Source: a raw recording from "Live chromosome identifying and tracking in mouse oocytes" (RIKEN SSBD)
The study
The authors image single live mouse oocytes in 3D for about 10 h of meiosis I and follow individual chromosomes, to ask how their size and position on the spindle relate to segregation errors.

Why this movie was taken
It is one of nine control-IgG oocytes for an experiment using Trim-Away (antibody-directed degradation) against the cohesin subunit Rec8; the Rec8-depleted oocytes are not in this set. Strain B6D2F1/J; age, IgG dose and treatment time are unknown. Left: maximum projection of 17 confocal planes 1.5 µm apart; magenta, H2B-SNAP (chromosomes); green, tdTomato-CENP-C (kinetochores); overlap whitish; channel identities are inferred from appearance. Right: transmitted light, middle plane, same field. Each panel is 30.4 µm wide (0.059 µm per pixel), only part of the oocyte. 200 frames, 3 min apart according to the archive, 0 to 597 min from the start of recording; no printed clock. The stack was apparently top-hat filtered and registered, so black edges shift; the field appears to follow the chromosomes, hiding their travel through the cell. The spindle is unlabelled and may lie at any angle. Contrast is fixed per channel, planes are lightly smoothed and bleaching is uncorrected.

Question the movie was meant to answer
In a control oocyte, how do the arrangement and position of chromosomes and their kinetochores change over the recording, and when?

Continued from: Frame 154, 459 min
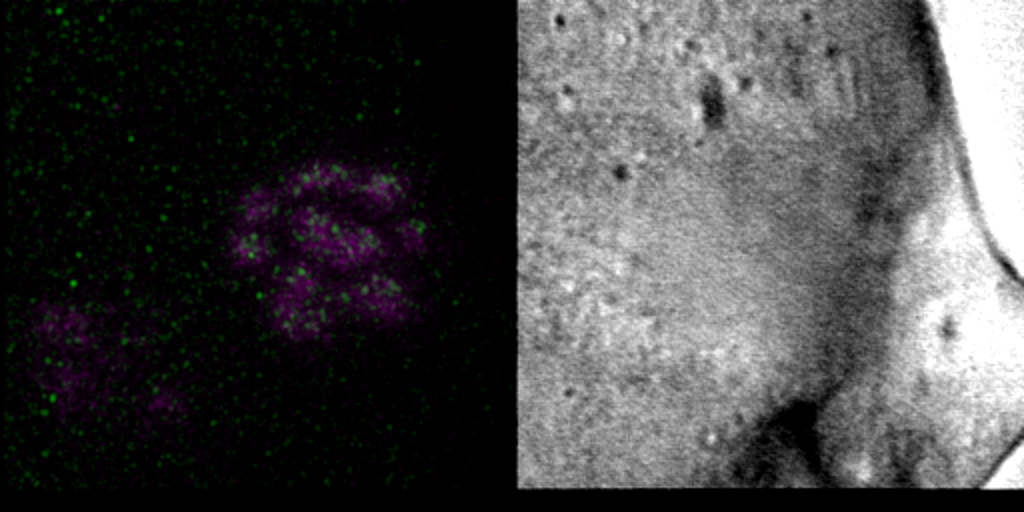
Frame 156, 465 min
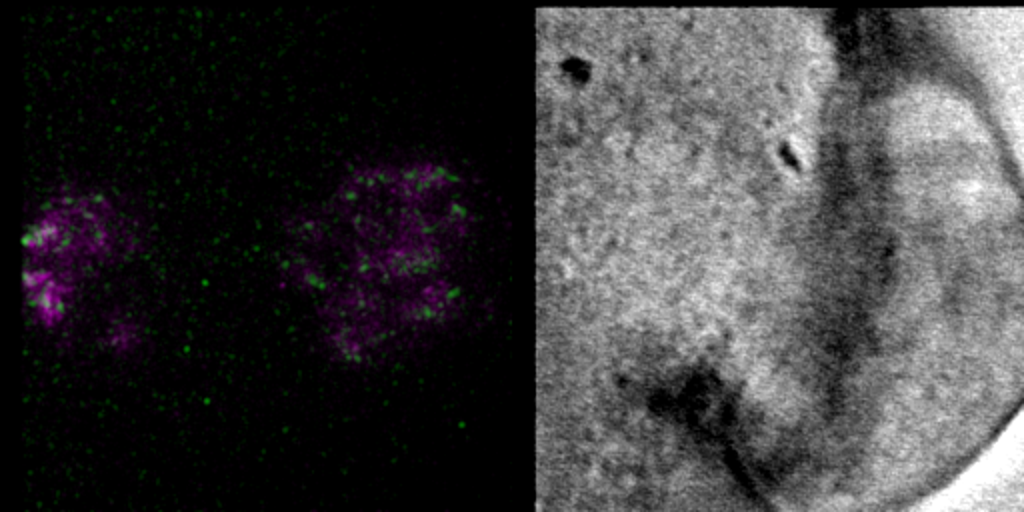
The oocyte is now driving one homologue set into the budding polar body while anaphase B pushes the other away. The spindle axis turns roughly another 20–25°, mostly by 462 min, ending nearly perpendicular to the local cortex. The set centres go from about 15 to 18 µm apart, then to at least 19 µm; the retained set is cut off by the field. Sliding of midzone microtubules probably drives this, though some apparent lengthening is the axis levelling out. The retained set's renewed brightness supports the earlier tilt explanation.

The leading set now straddles the dark boundary at the bulge's base in projection, many of its CENP-C foci still facing outward. The bulge turns less clear and more granular, perhaps as cytoplasm flows in. Its far side gains a rounded shoulder opposite the deepening dark wedge, so furrowing may be becoming two-sided, but the neck remains wide and abscission has not occurred.

One dim chromatin body sits slightly inward of the retained set at 459 and 465 min, possibly trailing; 20:20 segregation remains unverifiable.

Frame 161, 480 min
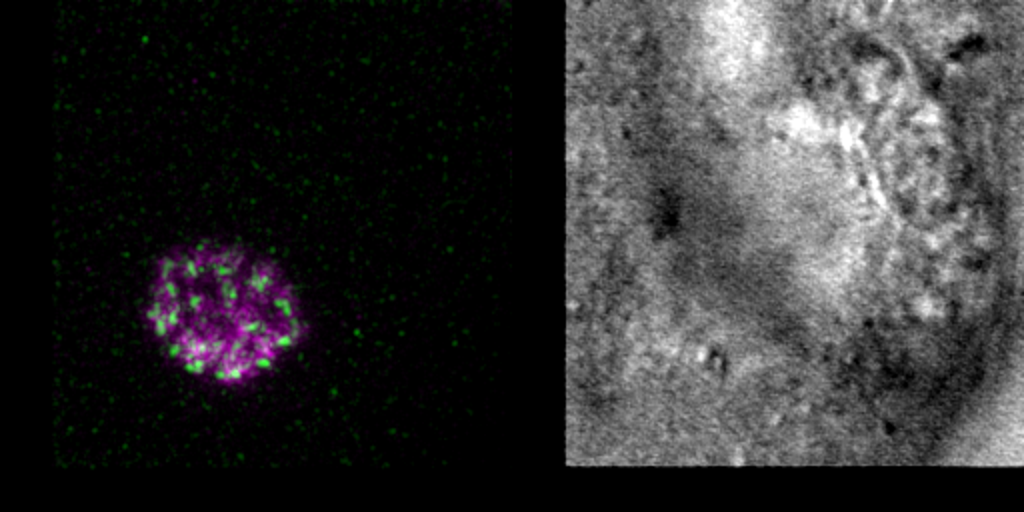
The oocyte is finishing anaphase I: the homologue sets pull further apart and the retained set gathers into one compact group. The set centres go from at least 21 µm apart at 468 min to about 23–25 µm by 471–477 min, so midzone sliding probably continues, though more slowly. Their axis, steady from 465 to 468 min, then turns back by nearly 50° in projection by 474 min, in the opposite sense to the swing that brought the leading set to the cortex. The boundary at the bulge turns with it, so this is probably whole-oocyte rotation rather than the spindle undoing its reorientation.

The possible trailing body joins the retained set by 471 min, so it is not a persistent laggard. That set changes from a cup open toward its partner into a rounded disc about 9 µm across, with roughly 20 distinct CENP-C foci. This fits chromosomes clustering, and the disc probably tilting toward the viewer, but is not a reliable count.

At 471–474 min the dim polar-body set lies largely beyond a bright boundary line, probably cell membrane. It leaves the field by 480 min as the field follows the retained set. The intervening zone becomes coarse and folded, suggesting a contracting neck, but closure cannot be confirmed.

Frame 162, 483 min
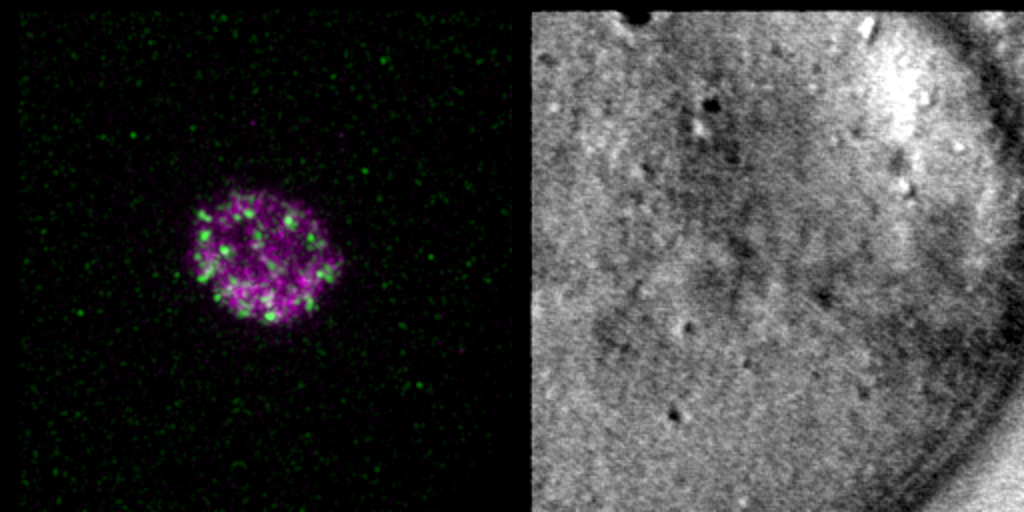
The retained homologue set holds steady as the oocyte leaves anaphase I; the dramatic change in transmitted light is most likely the imaged plane moving, not the neck closing. The set remains a disc about 9 by 8 µm. Many CENP-C foci keep their relative places, mostly around its margin, so neither a large turn nor a major rearrangement occurs within these 3 min. This fits a clustered set seen roughly end-on. H2B-SNAP stays patchy, with no sign of decondensation; in other mouse oocytes, persistent Cdk1 activity carries chromosomes into meiosis II without a nucleus forming.

The coarse, folded zone and bright boundary beside the set give way to fairly smooth cytoplasm and a smoothly curved cortex, roughly 13 µm from the set. Abscission would not remove the polar body and its neck so quickly, so they probably lie above or below this plane or outside the field. Closure and 20:20 segregation therefore remain unconfirmed.

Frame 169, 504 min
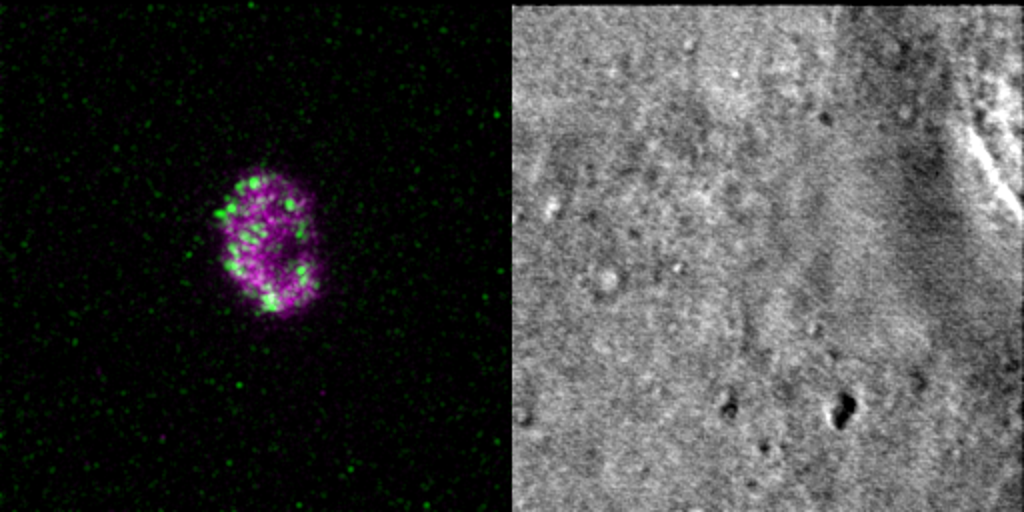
The oocyte keeps its retained homologue set clustered as it passes from anaphase I toward meiosis II, and the set turns rather than reorganizes. Its long dimension stays near 8.5–9 µm while its width falls gradually from about 8 to 6 µm, as expected if the flat disc seen end-on at 483 min is tilting toward edge-on; extra compaction could contribute. Many CENP-C foci now line the flank facing away from the reappearing boundary, fitting kinetochores that led toward the retained pole, though others remain on the opposite side.

The smooth cortex leaves the field by about 492 min. By 498 min a sharp bright line, probably membrane between oocyte and polar body, appears about 13 µm from the set and roughly parallel to it, with coarse material beyond. This supports the earlier view that these structures lay out of plane, with slow oocyte rotation probably bringing them back. Abscission remains unconfirmed, and the set shows neither decondensation nor a meiosis II arrangement.

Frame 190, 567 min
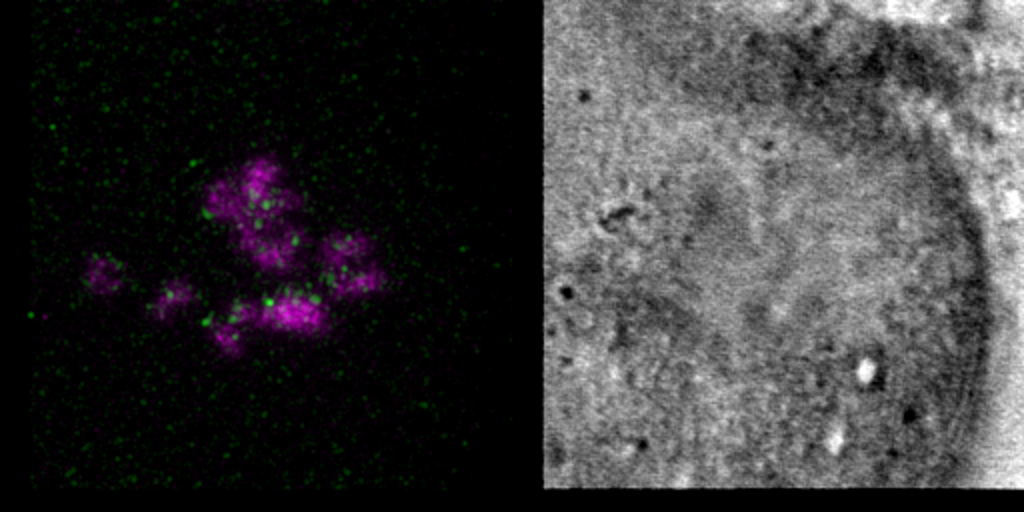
The oocyte goes straight on into meiosis II, and its retained chromosomes, each a sister pair held by centromeric Rec8, break out of their anaphase cluster. The set first turns edge-on: by 516 min it is a curved plate with CENP-C along the convex flank facing away from the polar-body boundary. CENP-C then falls by about half between 516 and 531 min while H2B-SNAP barely changes, before the chromosomes scatter. That is too abrupt for bleaching, and two other control oocytes show a similar drop at this stage. Kinetochores are probably reorganizing as meiosis I kinetochores give way to meiosis II, although brightness loss through declustering is possible.

The plate lengthens from about 9 to 14 µm by 534 min, splits at one end by 543–546 min, then scatters into separate groups by 558 min. At 567 min eight or so groups span about 18 µm, two of them well apart.

The chromatin stays condensed and forms no nucleus. A smoother, granule-poor zone expands beside and around the chromosomes, probably where a new spindle is assembling and pushing arms apart, resembling early prometaphase I. CENP-C has lost its one-sided arrangement; biorientation is not evident.

Chromatin beyond the dark boundary at 558 min is probably the polar-body set. Abscission and the 20:20 count remain unverified.

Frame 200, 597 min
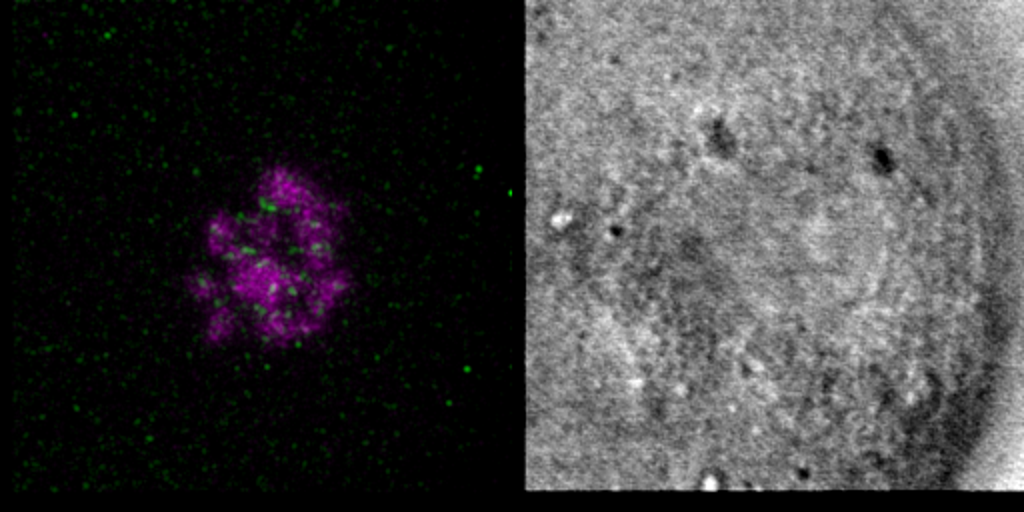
The oocyte is congressing its retained chromosomes toward a meiosis II spindle. Their scatter at 567 min was therefore temporary. The nearer stray reaches the group by 585 min, while the farther one still sits 11–12 µm from the group's centre. It then moves in quickly, covering about 3 µm in the next 3 min and touching its neighbour by 591 min, when the pair forms a chain at the group's flank; by 597 min no chromosome is isolated. At 576–582 min the farther stray's CENP-C foci lie on the side facing the group. This suggests kinetochore-led pulling, at about 1 µm/min in projection, though spindle rotation in depth could exaggerate the speed.

The set shrinks from about 18 to 12 by 10 µm across, becoming a loose ring by 591–597 min with many foci toward its interior, either a belt around microtubules or a forming plate seen end-on. Neither biorientation nor metaphase II alignment is established.

Chromatin remains condensed in granule-poor cytoplasm, about 13 µm from smooth cortex. The polar-body region has left view, so closure and 20:20 segregation remain unverified. Anaphase I began about 7 h after germinal vesicle breakdown.

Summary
Cyclin B–Cdk1 starts meiosis I. Kinetochores and arm-bound motors then place bivalents on a spindle until APC/C and separase release the homologues; these drivers are known from other work, not imaged here. The oocyte begins with chromatin around an intact nucleolus (0 min) and breaks down its germinal vesicle at about 21–27 min. Chromosomes condense by 51 min, then scatter and individualize (57–102 min). From about 192 min, bivalents increasingly stretch between opposed CENP-C foci, but one leaves the group for some 40 min (252–291 min), another joins only at about 350 min, and no tight plate is seen (426 min). Bivalents draw together at 447 min, and anaphase I is under way by 450 min, about 7 h after breakdown. The cortex bulges at 453 min, the separation axis turns toward it by 459–465 min, and one set enters the presumed polar body. The retained set forms a compact disc (480 min), then re-scatters without decondensing (534–567 min) and gathers into a loose ring by 597 min, probably on a meiosis II spindle.

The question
The movie answers this partly. It clearly gives the order and timing of arrangements: perinucleolar chromatin (0 min), scattered bivalents (72–102 min), gradual biorientation (231–354 min), loose alignment with small excursions (369–411 min), separation (450–453 min), and a retained cluster (480 min) that disperses and regathers (567–597 min). Kinetochore behaviour is partly resolved: clustered foci separate, then lie at opposite rod ends, then lead one set poleward, and CENP-C falls by half on entry to meiosis II (516–531 min). Position on the spindle, metaphase onset and individual chromosome paths remain uncertain because the spindle is unlabelled and projection overlaps bodies. No persistent laggard is seen, but 20:20 segregation is unverified. This single control cannot show what Rec8 loss does.

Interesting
1. A bivalent travels about 8 µm out of the group and back (249–294 min), later excursions shrink to 1–2 µm (369–390 min) and under 1 µm (405–411 min), and the set is still loose at 426 min, yet anaphase has begun by 450 min. The checkpoint may tolerate imperfect alignment, or an oblique metaphase may look loose. Confidence is high for the early excursion, moderate for the later ones and low for checkpoint tolerance. Test: label tubulin and Mad2, and track bivalents in the original 3D stacks.

2. The cortex bulges by 453 min, when the separation axis has turned only about 30° since 450 min; roughly another 90° follows by 465 min. Cortical contraction could help rotate the spindle, but the two begin within one 3-min step, and actin-driven movement of the spindle into the cortex is known after anaphase I onset (PMC6168559). Confidence is high that most of the turn follows the bulge, low in which starts first or in causation. Test: image actin, myosin II and microtubules together at shorter intervals, with acute myosin or Arp2/3 inhibition at anaphase onset.

3. Retained chromosomes scatter to about 18 µm after anaphase, then regather, with one stray moving in quickly (585–591 min). Meiosis II may repeat the outward-pushing and congression steps of meiosis I. Confidence is high in the scatter and moderate in the mechanism. Test: label the spindle and perturb chromokinesins such as Kid, or kinetochore motors, after anaphase I.

